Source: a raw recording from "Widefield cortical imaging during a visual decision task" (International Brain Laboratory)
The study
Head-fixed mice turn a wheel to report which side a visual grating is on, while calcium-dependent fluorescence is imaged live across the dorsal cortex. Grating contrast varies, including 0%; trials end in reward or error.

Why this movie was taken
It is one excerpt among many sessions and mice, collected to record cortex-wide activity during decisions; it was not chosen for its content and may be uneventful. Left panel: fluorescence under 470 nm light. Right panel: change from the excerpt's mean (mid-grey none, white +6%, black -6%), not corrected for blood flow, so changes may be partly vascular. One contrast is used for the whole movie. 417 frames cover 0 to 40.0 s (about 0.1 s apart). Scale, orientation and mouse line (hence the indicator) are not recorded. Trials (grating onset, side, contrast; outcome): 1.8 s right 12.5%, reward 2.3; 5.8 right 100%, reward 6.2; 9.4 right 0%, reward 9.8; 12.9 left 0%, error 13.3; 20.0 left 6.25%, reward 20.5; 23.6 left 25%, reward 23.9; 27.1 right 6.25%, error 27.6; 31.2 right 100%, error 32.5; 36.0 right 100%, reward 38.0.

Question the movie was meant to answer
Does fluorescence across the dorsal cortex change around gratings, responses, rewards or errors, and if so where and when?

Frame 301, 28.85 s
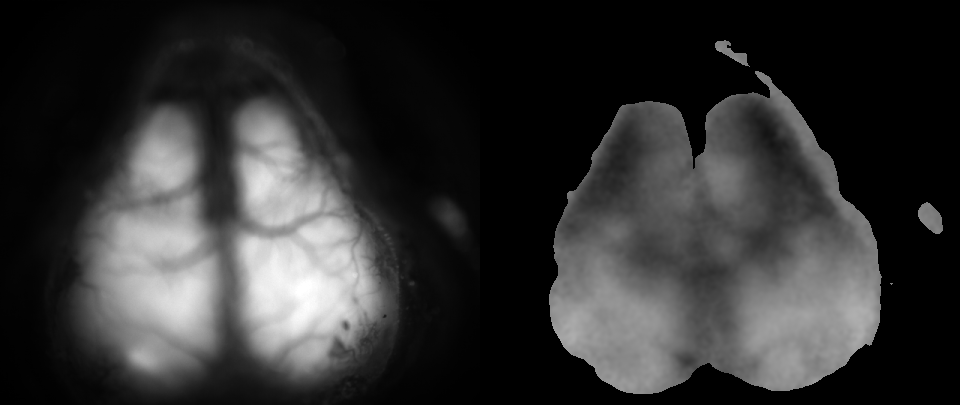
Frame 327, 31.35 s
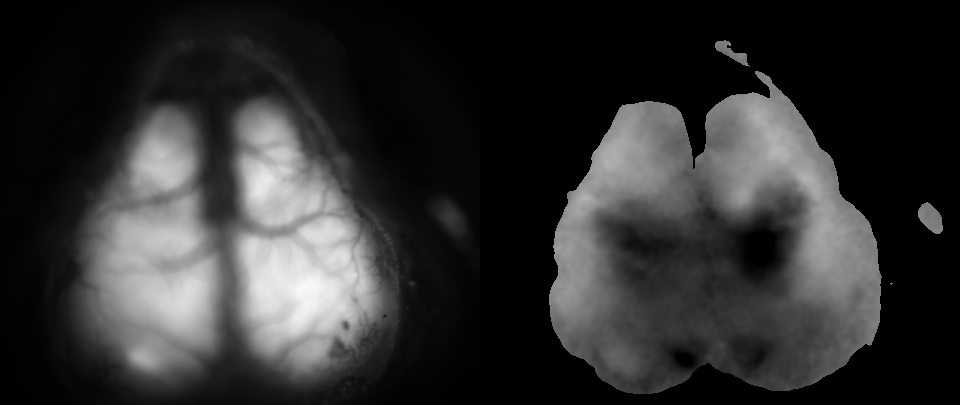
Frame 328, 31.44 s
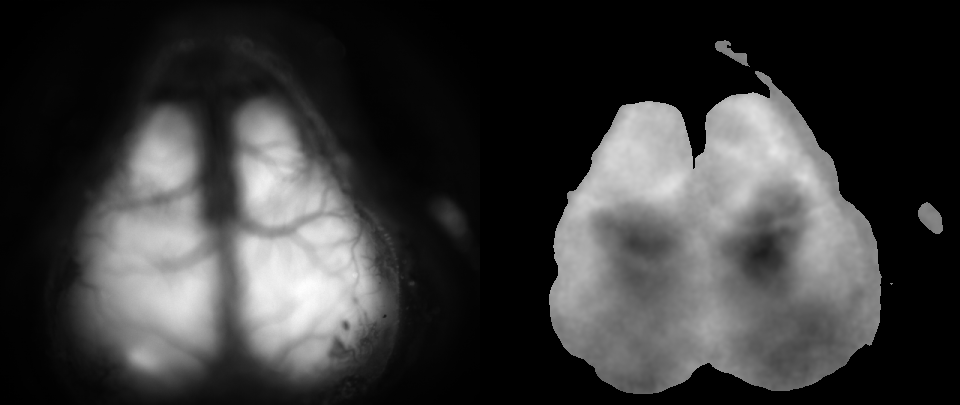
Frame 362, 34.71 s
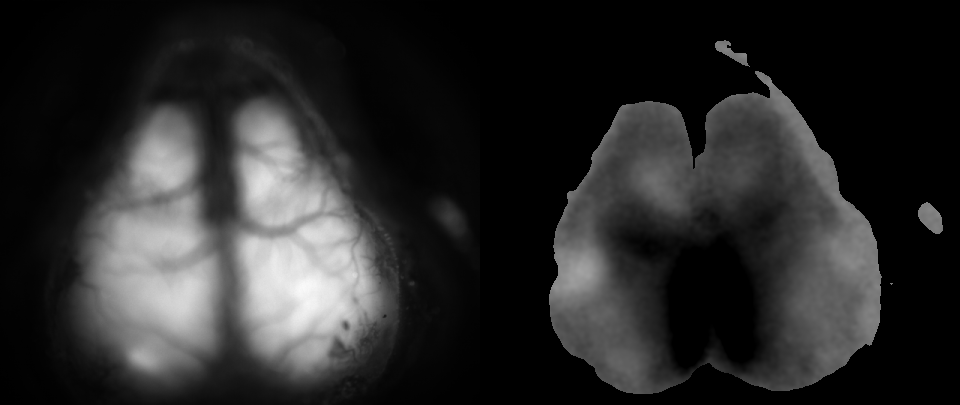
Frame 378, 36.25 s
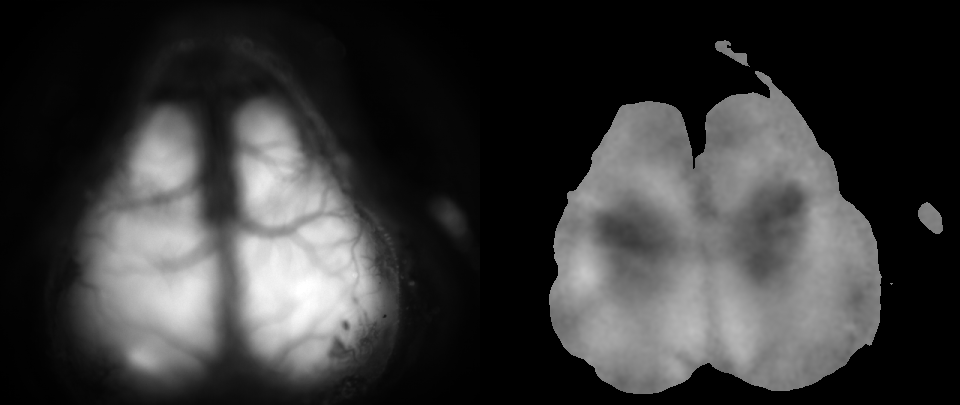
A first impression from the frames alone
The two slow choices start from a deep, focal sensorimotor trough, although both gratings have full contrast. Listed latencies are 0.3-0.5 s on seven trials, including low and zero contrast, but 1.3 and 2.0 s on the 31.2 and 36.0 s trials. On both slow trials the paired sensorimotor areas are still dark at onset (31.35 s, and 35.96-36.25 s). On six of the seven fast trials they are at or above their mean by onset. Inference: cortical state before onset may predict readiness better than contrast does. The visual step still appears on both slow trials, so the delay could lie between vision and action. The 23.6 s trial is a counterexample: it begins dim yet is answered in 0.3 s. Its trough was more diffuse, so trough pattern or duration may matter. Nine trials cannot separate this from drift in engagement late in the excerpt.

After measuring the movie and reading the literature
Sensorimotor dip precedes two slow choices; link weak
In one mouse, 5 of 6 slow choices over three sessions began while limb-related cortex was unusually dim compared with the rest of the cortex, but this held for 0 of 4 slow choices in three other mice, and the two original slow trials still showed a prompt rise in cortical signal.

No wheel, body video, block identity or blood-flow channel comes with this record, so cause is untested throughout.

Seen: limb sensorimotor cortex dims between trials (7 of 9 onsets here have a dip in the preceding 3 s; 35 of 48 in five other movies). The first reader noted that both slow choices, to full-contrast gratings, begin inside a dip. The unclipped raw panel confirms it: -6.6% and -5.1% at onset. Relative to the whole cortex these are the two lowest of nine trials, and the dip had lasted 2.3 and 1.5 s, against at most 0.6 s on seven fast trials. Depth alone does not separate them: 23.6 s was at -6.1% and answered in 0.3 s. Five of seven fast trials, not six, had recovered by onset.

The boldest claim kept is for one mouse. In FD_36, 5 of 6 slow trials over three sessions had one of the two lowest focal levels of their excerpt; in three other mice, 0 of 4. The cut-offs were chosen after seeing the data, and across all latencies in the other two FD_36 sessions focality is unrelated to speed (r -0.18, p 0.45).

Across 53 trials in the other movies, mean level did not predict latency (p 0.18). Deep levels preceded 4 of 8 slow and 8 of 45 fast trials. Long dips preceded 3 of 8 and 3 of 45 (p 0.04), but the relation depends on threshold, is partly shared by whole cortex, and weakens when post-error trials are removed (r 0.23, p 0.17, all movies). A pre-onset rise did not mark fast trials: 20 of 45 fast, 5 of 8 slow.

The idea that delay lies between vision and action fits poorly here. On both slow trials sensorimotor signal rose most steeply 0.24-0.25 s after onset, as on three fast trials; a comparable rise at random times has p 0.012. The extra time then follows the cortical rise, perhaps a hesitant turn (inference). This holds for 2 of 2 trials here but 5 of 8 slow trials elsewhere. The visual step was within or at the edge of random variation.

Rivals fit as well. Both trials follow errors, which carry a 2 s timeout in this task; both are right gratings after left trials; both come last; part of the dimming may be vascular.

A pre-stimulus somatosensory state that tracks reaction time is published as 3-6 Hz power, with mean fluorescence slightly lower before choices, opposite to this reading. What remains new is a focal-level marker in one mouse, a weak lead.

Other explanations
1. Post-error state or timeout, 35%: both slow trials here follow errors; IBL uses a 2 s timeout. Elsewhere slow trials are 2 of 11 post-error and 6 of 37 post-reward, and 20.0 s here is post-error yet fast. The weakening of the trough relation among post-reward trials favours this rival.
2. Side bias or block prior, 35%, can coexist with rival 1: wrong on right gratings at 27.1 and 31.2 s, slow on right at 36.0 s, after left trials. Block is not recorded; untested.
3. Blood flow: signal is uncorrected and dips lie 2-4 s after activity; a share is likely and untestable. Against a wholly vascular dip: patches not vessel-shaped, and a -5.3% trough after a peak of only 2.8%.
4. Engagement drift: the slow trials are the last two of nine. Untested.
5. Chance with many measures and few slow trials: 25-30%.
6. Display clipping, saturation or gross image motion: rejected.

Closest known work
Nearest: PMC7758730 (passages opened; Jacobs et al. 2020). Same: widefield, wheel task, pre-stimulus state correlates with reaction time, most strongly in somatosensory cortex. Differs: 3-6 Hz power rather than level, haemodynamically corrected; mean baseline fluorescence was slightly LOWER before choices than misses, opposite in direction. Left as new: focal level and time in the dip as the predictor, in one mouse.
PMC8324299 (passages): broad bilateral activity precedes wheel movement and is absent on NoGo; pre-stimulus baseline is removed, so the dip is not addressed.
PMC12408363 (passages): block prior in all dorsal areas; bears on rival 2.
PMC11016285 (passages): pupil and uninstructed movement predict engaged, biased and disengaged states; no cortical imaging in passages read.
PMC8186564 (passages): on long-latency hits fluorescence rises gradually with other overt movements before the lick; the same could explain the early rise here.

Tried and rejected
Could processing produce it? Clipping of the display and saturation: no. The baseline is the mean of a 40 s excerpt, so levels and ranks are relative to each excerpt; nine to twelve trials per excerpt make ranks coarse. Excerpt edges cut short the time in trough of first trials; without them r is 0.44, p 0.004. Frames at about 0.1 s and event times to 0.1 s limit lags to about ±0.1 s. Subtracting the whole cortex includes vessels.
Mean SM level over 0.5, 1, 1.5 and 2 s: no relation (r -0.22 to +0.09). Slope and contrast: none. Time in trough, other movies: significant at percentile thresholds 33 and 40 (r 0.37, 0.33), not 20, 25, 50 (0.12, 0.21, 0.22). Frontal box: none (r -0.09 to 0.20); whole cortex r 0.17-0.29, p 0.04 at threshold 50, so not clearly specific. FD_14 alone: r 0.11. None corrected for multiple tests.
First retrosplenial boxes lay on the sinus and were dropped. 3-6 Hz power not attempted: 10.4 frames/s does not resolve it. ROI size was not varied. My first version said fast trials were already rising before onset; a check does not support that as a distinction.

